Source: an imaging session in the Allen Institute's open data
# Inhibitory activity in visual cortex keeps changing while the picture stands still

A mouse runs in front of a screen of motionless stripes, waiting for them to turn. Nothing happens for ten, twenty, sometimes seventy seconds. One might expect the inhibitory neurons of its primary visual cortex to respond when the stripes appear and then settle. In this session they did not. At least a quarter of them grew steadily more active for about twenty seconds, and each new grating knocked them back down. Meanwhile the population held a detailed record of the stripes on the screen, and a fainter one of the stripes that had just gone.

After 24 minutes the mouse abruptly gave up the task, while the gratings kept changing. All three signals survived, so they seem to belong to seeing and need no work for reward.

## The circuit and the experiment

The upper layers of cortex contain several families of inhibitory neuron. Parvalbumin (PV) cells inhibit the cell bodies of excitatory neurons, and somatostatin (SST) cells inhibit their dendrites. VIP cells, common in upper layer 2/3, mainly inhibit SST cells and are inhibited by them in return. Layer 1 has further types of its own. Here all inhibitory families carried the calcium indicator jGCaMP8s, with nothing to mark which cell was which. Every family name attached to a result below is therefore a guess.

One four-month-old male mouse was imaged for an hour in eight planes, nominally 22 to 286 µm deep, about 11 times a second. Two planes lay only 4 µm apart and largely showed the same neurons. Counting those once, and leaving out cells near the drifting edges of the image, gives 399 cells. Activity is given as ΔF/F, the fractional change in a cell's fluorescence.

The mouse was at the first stage of learning a change-detection task. A static grating stayed on the screen, with no blank gaps, until it switched between vertical and horizontal. A prompt lick earned water, and an early lick postponed the switch. There were 272 changes, a median of 9.5 seconds apart; 17 came with free water and are not scored. Each orientation came in two versions, rotated 180° from each other, which I call twins. Twins share an orientation and presumably differ in where their light and dark bars fall.

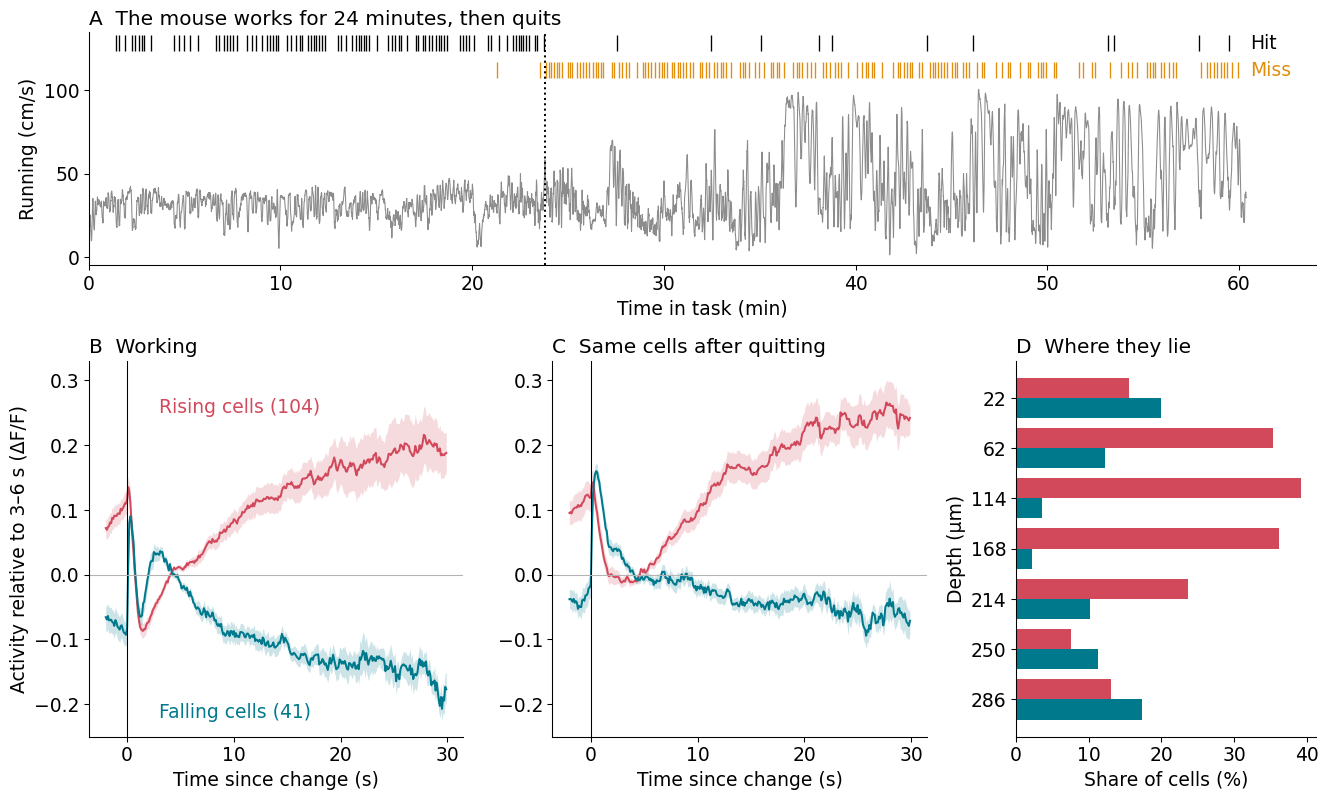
For the first 24 minutes the mouse caught 89 of 91 changes, with a median reaction time of 0.30 seconds (panel A). It licked at only 3 of 15 sham changes, when the grating stayed the same, although early licks cut short two-thirds of its trials. Then, having earned about 0.9 ml of water, it quit. Its 11 hits on the remaining 164 changes were about what stray contacts with the lick sensor, mostly during sprints, would give by chance. The mouse did not doze. It ran for 90% of the session, steadily while working and in faster bursts afterwards.

## A quarter of the cells climb while nothing happens

While the mouse worked, 32 gratings lasted at least 15 seconds. Under them, 104 cells (26%) were reliably more active at 12–15 seconds than at 3–6 seconds, by an average of 0.12 ΔF/F. Another 41 cells (10%) fell, by 0.10 (panel B; shading shows standard errors). The climb had a time constant of roughly 12 seconds, but few gratings lasted long enough to pin this down, and anything from about 6 to 45 would fit. Rising cells made up 37% of the population between 62 and 168 µm but only 10% at 250 µm and below. Falling cells were commonest in the shallowest and deepest planes (panel D).

The 34 long gratings after quitting provide an independent test (panel C). Of the 104 rising cells, 102 rose again, now by 0.16, and the climb spread to 230 cells in all. Falling cells were much less consistent: 25 of the 41 fell again, only 12 of them reliably, and the group's decline shrank to 0.04.

Movement does not explain the climb. The working mouse ran at 33 cm/s early in a long grating and 34 cm/s late in it, and licked equally often at both times. The rise was about six times larger in cell bodies than in the surrounding mesh of fibres, the neuropil. Nor does it look like anticipation of water. It outlasted the mouse's interest in water, and its height just before a change did not predict reaction time.

Other work suggests what it may be. During ten seconds of a drifting grating, VIP and PV populations gradually gain activity, with time constants of about 6 to 8 seconds, while most SST cells lose it (Heintz and colleagues, 2022). Later in the present task, VIP cells ramp up in the grey gaps between familiar pictures and are suppressed when a picture appears (Garrett and colleagues, 2020). Here a ramp appears at the first stage of training, with no gaps at all, at a pace compatible with that seen under drifting gratings. My best guess is that the rising cells are largely VIP cells, gradually released as the visual drive to their inhibitors adapts. If so, a long wait would progressively relieve excitatory dendrites of inhibition.

## Every change resets the climb, whether or not the mouse responds

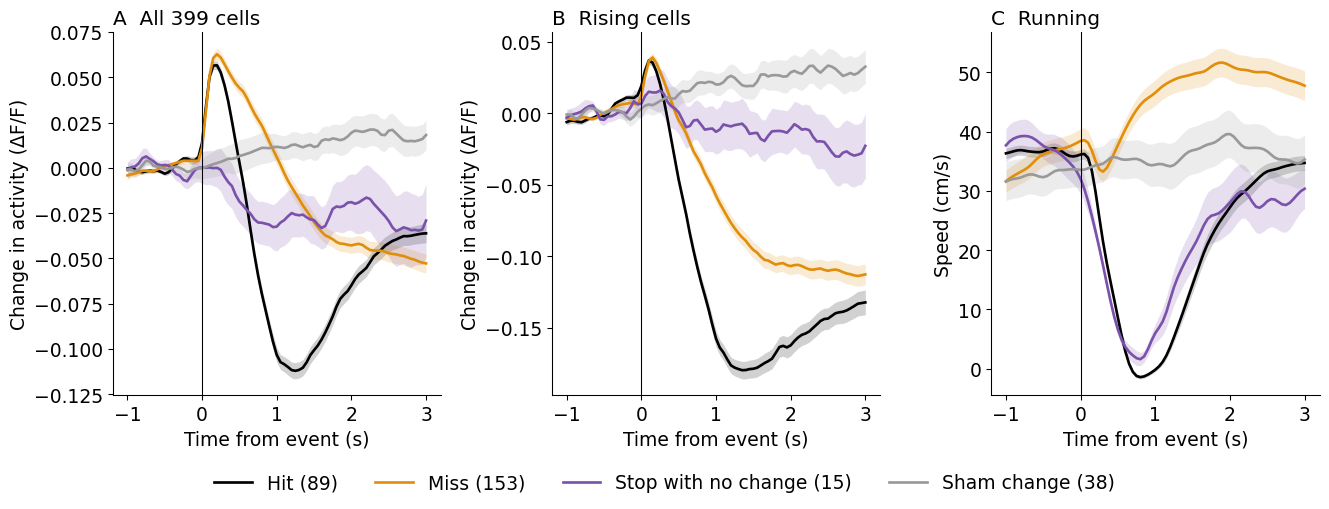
A change first produced a brief burst in 313 cells (78%). The burst began within about 50 ms of the switch and had passed half its height by 70 ms, well before the lick. It recruited 53% of cells in the shallowest plane and 96% in the deepest. Sham changes produced nothing.

The burst was nearly indifferent to behaviour (panel A). It averaged 0.051 ΔF/F on hits during work and 0.055 on the misses after quitting, and the same cells carried it in both cases (correlation across cells, 0.84). When the mouse stopped answering, news of the change was still reaching this circuit at full strength. The failure presumably lay in motivation or in later stages of the decision.

The two slow groups took the change very differently. Falling cells jumped by 0.13. Rising cells managed only 0.03 and then collapsed (panel B). Two to three seconds later they stood 0.15 below their previous level on hits and 0.11 below on misses. They dropped by 0.14 even on 17 misses through which the mouse kept running fast. Through sham changes they went on climbing, and when the working mouse halted of its own accord they barely moved.

The reset therefore follows the new picture. The probable mechanism is that fresh stripes engage unadapted inputs, which drive interneurons such as the falling cells, which in turn suppress the rising ones.

## Most of the population goes quiet as the mouse stops to drink

Hits added an early, deep dip. About a second after the change, as the mouse stood still and drank, 321 cells (80%) dropped below their earlier level and only 31 were above it. The population mean fell by 0.10 ΔF/F, twice the size of the visual burst, and had largely recovered by three seconds. On misses, when the mouse tended to speed up instead, the mean was down only about 0.01 at that moment, and sank to 0.05 below its earlier level over the next two seconds.

Running is known to excite many interneurons, so stopping is the obvious explanation. It seems to be only part of it. Fifteen halts with no change and no water involved a similar, slightly briefer loss of speed (panel C), yet lowered activity by just 0.03. Twelve bouts of unrewarded licking lowered it by 0.04. A change and a stop together came closer: 14 misses on which the mouse happened to brake hard gave 0.05, half the dip with no water at all. A shift of focus during drinking is an unlikely cause. Cells that brightened as the tissue drifted over the hour, and cells that dimmed, dipped equally often (83% of each), whereas a focal shift should push them in opposite directions.

A brief withdrawal of the arousal-related input that supports interneurons during running could produce such a dip. However, reward, vigorous licking and a full stop came together, and almost only in the first 24 minutes, so it cannot be called a pure reward signal. It also sits awkwardly with the VIP guess. Reward activates most VIP cells across the cortex during an auditory task (Szadai and colleagues, 2022), whereas the rising cells here were at their lowest during drinking.

## The cells hold on to the picture, down to which twin it is

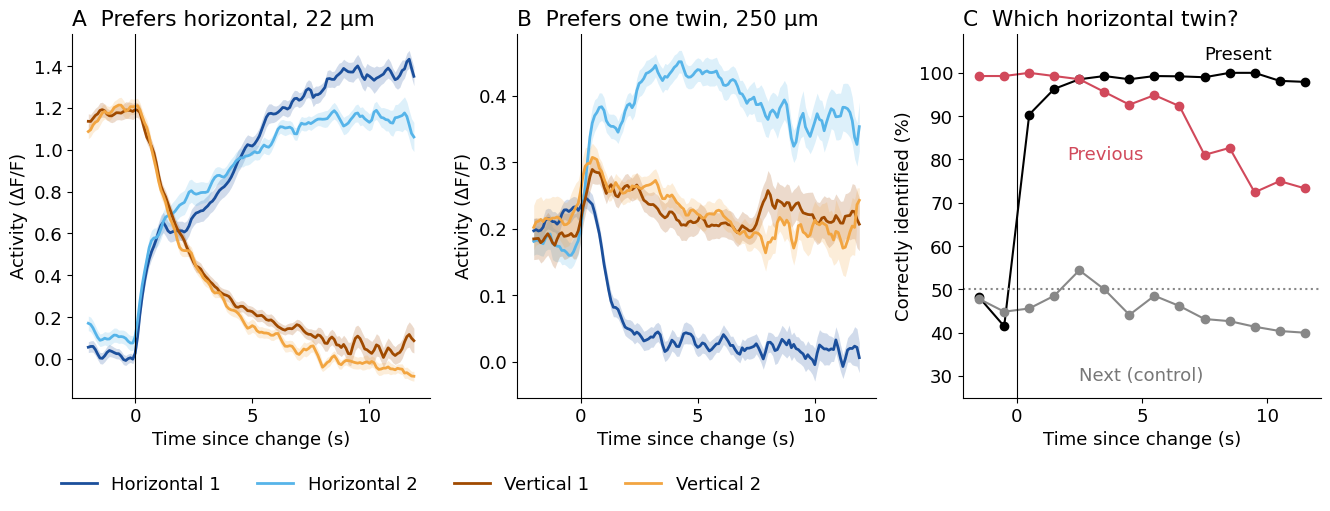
Interneurons in mouse visual cortex are often described as broadly tuned, because they pool input from many different neighbours. Under a lasting grating, these cells were surprisingly particular. Three to six seconds after a change in the working period, with running speed accounted for, 56% distinguished vertical from horizontal. In addition, 44% distinguished the two horizontal twins and 29% the two vertical twins. After quitting, the figures were 69%, 55% and 25%.

Panels A and B show two of the clearest cells, after quitting. One, at layer 1 depth, turns on for either horizontal grating and stays on. The other is excited by one horizontal twin and suppressed by the other. Among selective cells, the typical difference between horizontal twins (0.13 ΔF/F) was as large as that between orientations (0.10). Preferences split about evenly between the horizontal twins, and close neighbours were only weakly alike, which argues against stray screen light. The vertical pair was lopsided, with about four in five selective cells favouring the same twin.

The population identified which of the four gratings was present on 93% of held-out trials during work and 96% afterwards. Running speed alone gave 22% and 28%, around the chance level of 25%.

This pattern formed slowly. The horizontal twins could be told apart within the first second, but the difference between them took about three and a half seconds to reach 90% of its full size. It halved within about half a second of the grating's removal, so a sluggish indicator is unlikely to be the whole reason. Once formed, it lasted. At 27–30 seconds, orientation was still read correctly for all 16 gratings that survived so long, and the horizontal twin for 9 of 10.

The likely source is sustained input from cells that signal light or dark at one place in the visual field, pooled unevenly enough that a preference remains. Small eye movements during running may keep that input refreshed. Whatever adapts during the slow climb, it does not erase the picture.

## The previous grating leaves a trace that turns partly negative

Four to six seconds after a horizontal grating had been replaced by a vertical one, the cells still revealed which horizontal twin it had been, on 93% of 136 held-out trials. Shuffled trial labels never exceeded 61%. The next grating, which the cells could not know, was read at chance. Accuracy faded to about 70% by twelve seconds (panel C above). Vertical twins left a weaker trace, read at 68%. The trace was thinly spread: fewer than 30 cells in either period showed it reliably on their own.

Leftover calcium would preserve a fading copy of the old pattern. Instead the old pattern vanished in two to three seconds and then reversed slightly. After quitting it reached about 10% of its original strength with the opposite sign; during work the reversal, about 5%, was too small to be sure of. About six in ten cells that had favoured the departed twin were less active after it than after its partner. Estimates of spiking, which discount the slow decay of calcium, still identified the previous twin on 82% of trials.

A negative afterimage would produce such a reversal. Pathways that have adapted to a bright or dark bar respond differently to whatever falls there next, and that could begin as early as the retina. The trace was far from an exact negative, though. Across cells it correlated with the original pattern at only −0.15 during work and −0.34 afterwards. Much of it may be an interaction between the old stripes and the new ones. Nothing suggests that the mouse used it as a memory.

## Preference between the horizontal twins drifts within the hour

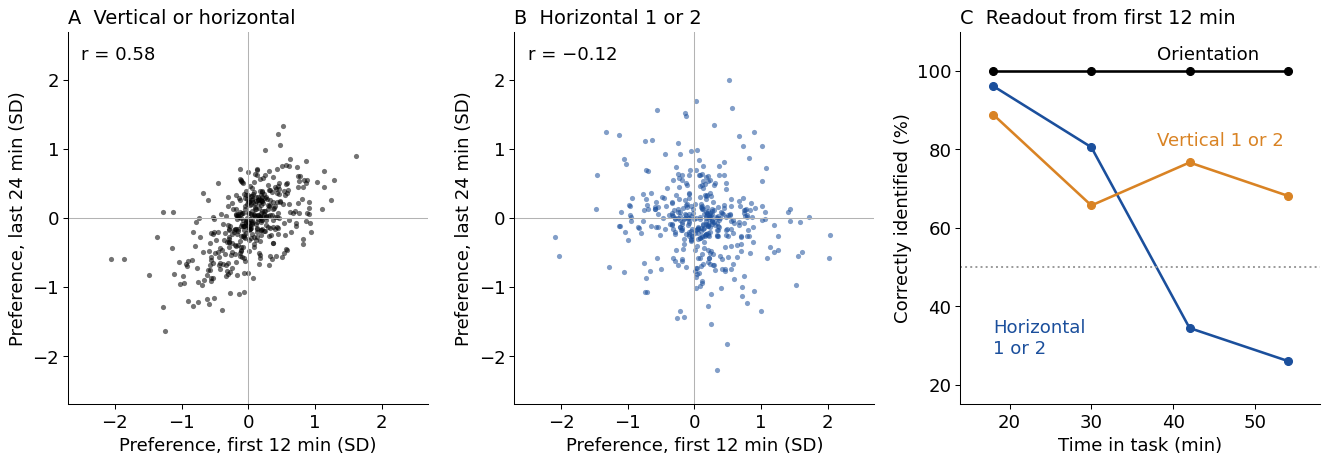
Orientation preferences were fairly stable between the first 12 minutes and the last 24, correlating at 0.58 across cells (panel A, where each dot is a cell and preference is scaled by that cell's variability). Preferences between the horizontal twins correlated at −0.12 (panel B). Of 46 cells with a clear twin preference at both times, 29 had switched sides. Only 5 of 101 had switched orientation.

The cells had not simply become noisy. Within any 12-minute stretch, separate trials gave similar twin preferences (correlations of 0.68 to 0.89). The pattern moved progressively, its likeness to the opening stretch falling through 0.64, 0.23 and −0.10 to −0.12. A readout fixed in the first 12 minutes named the orientation on all 228 later trials. For the horizontal twins it fell from 96% correct to 26%, wrong more often than right (panel C). Preferences between the vertical twins held up better, correlating at 0.43.

The tissue did drift under the microscope, and many cells changed in brightness. But the 77 cells with the steadiest brightness showed the same contrast, 0.53 for orientation and −0.05 for horizontal twins. Accounting for running speed made no difference.

I doubt that this is rewiring. A slow vertical shift in gaze would slide horizontal bars across receptive fields, while sparing orientation and largely sparing vertical bars. Coarse patches of twin preference in the neuropil also rearranged, as a shifted image would predict, although they did not slide as one rigid pattern. No eye measurements were available, so this remains a guess. Behavioural change is known to contribute to apparent drift in visual responses (Sadeh and Clopath, 2022). The session shows how one feature of a cortical code can appear to turn over completely while another, in the same cells, stays readable.

## Without a new stimulus, the rising cells still move together

Under an unchanging grating, activity fluctuated beyond what the grating, its age and running could explain. During work, the largest shared fluctuation made up 17% of this remainder. Most cells took some part, but those that took part most were those that climbed most, as measured separately after quitting (correlation, 0.74). The match was weaker when the periods were swapped (0.36). The rising cells thus tend to move as a group. Arousal could be what moves them, or so could eye movements that shift the stripes on the retina.

They did not simply see-saw with the falling cells. Spontaneous fluctuations of the two groups were only weakly opposed during work (−0.1 to −0.2) and positively related afterwards (about 0.3). If the groups inhibit one another, shared input must largely mask it.

The session also began and ended with about 20 seconds without a grating, presumably a blank screen. The last grating had just reset the rising cells when it vanished, and they leapt from 0.09 to 0.45 ΔF/F in about two seconds, even though the mouse slowed down. They then held a level that only their largest climbs had approached. That fits release from suppression by the stripes, and agrees with the finding that high-contrast gratings suppress VIP cells (Millman and colleagues, 2020).

The opening blank was different. The falling cells were quiet, as expected: 40 of 41 were less active than under the first fresh gratings. But the rising cells were about as active as under those gratings. Their climb was also weak at that stage, 0.05 in the first six minutes against 0.15 for the rest of the working period. They may need a rebound from prolonged stimulation, or an arousal state that developed during the session. Each blank occurred only once, and baseline fluorescence drifted between them, so these are leads to follow.

## What this session adds

In this one mouse, inhibitory neurons carried at least three things about a motionless scene: what it was, roughly how long it had been there, and what had preceded it. None required task performance. The main thing that disappeared when the mouse quit was the widespread lull that accompanied drinking. Whether the rising cells really are VIP cells, and whether their slow climb is the raw material for the faster ramps seen in trained animals, will need molecular identification and later sessions.

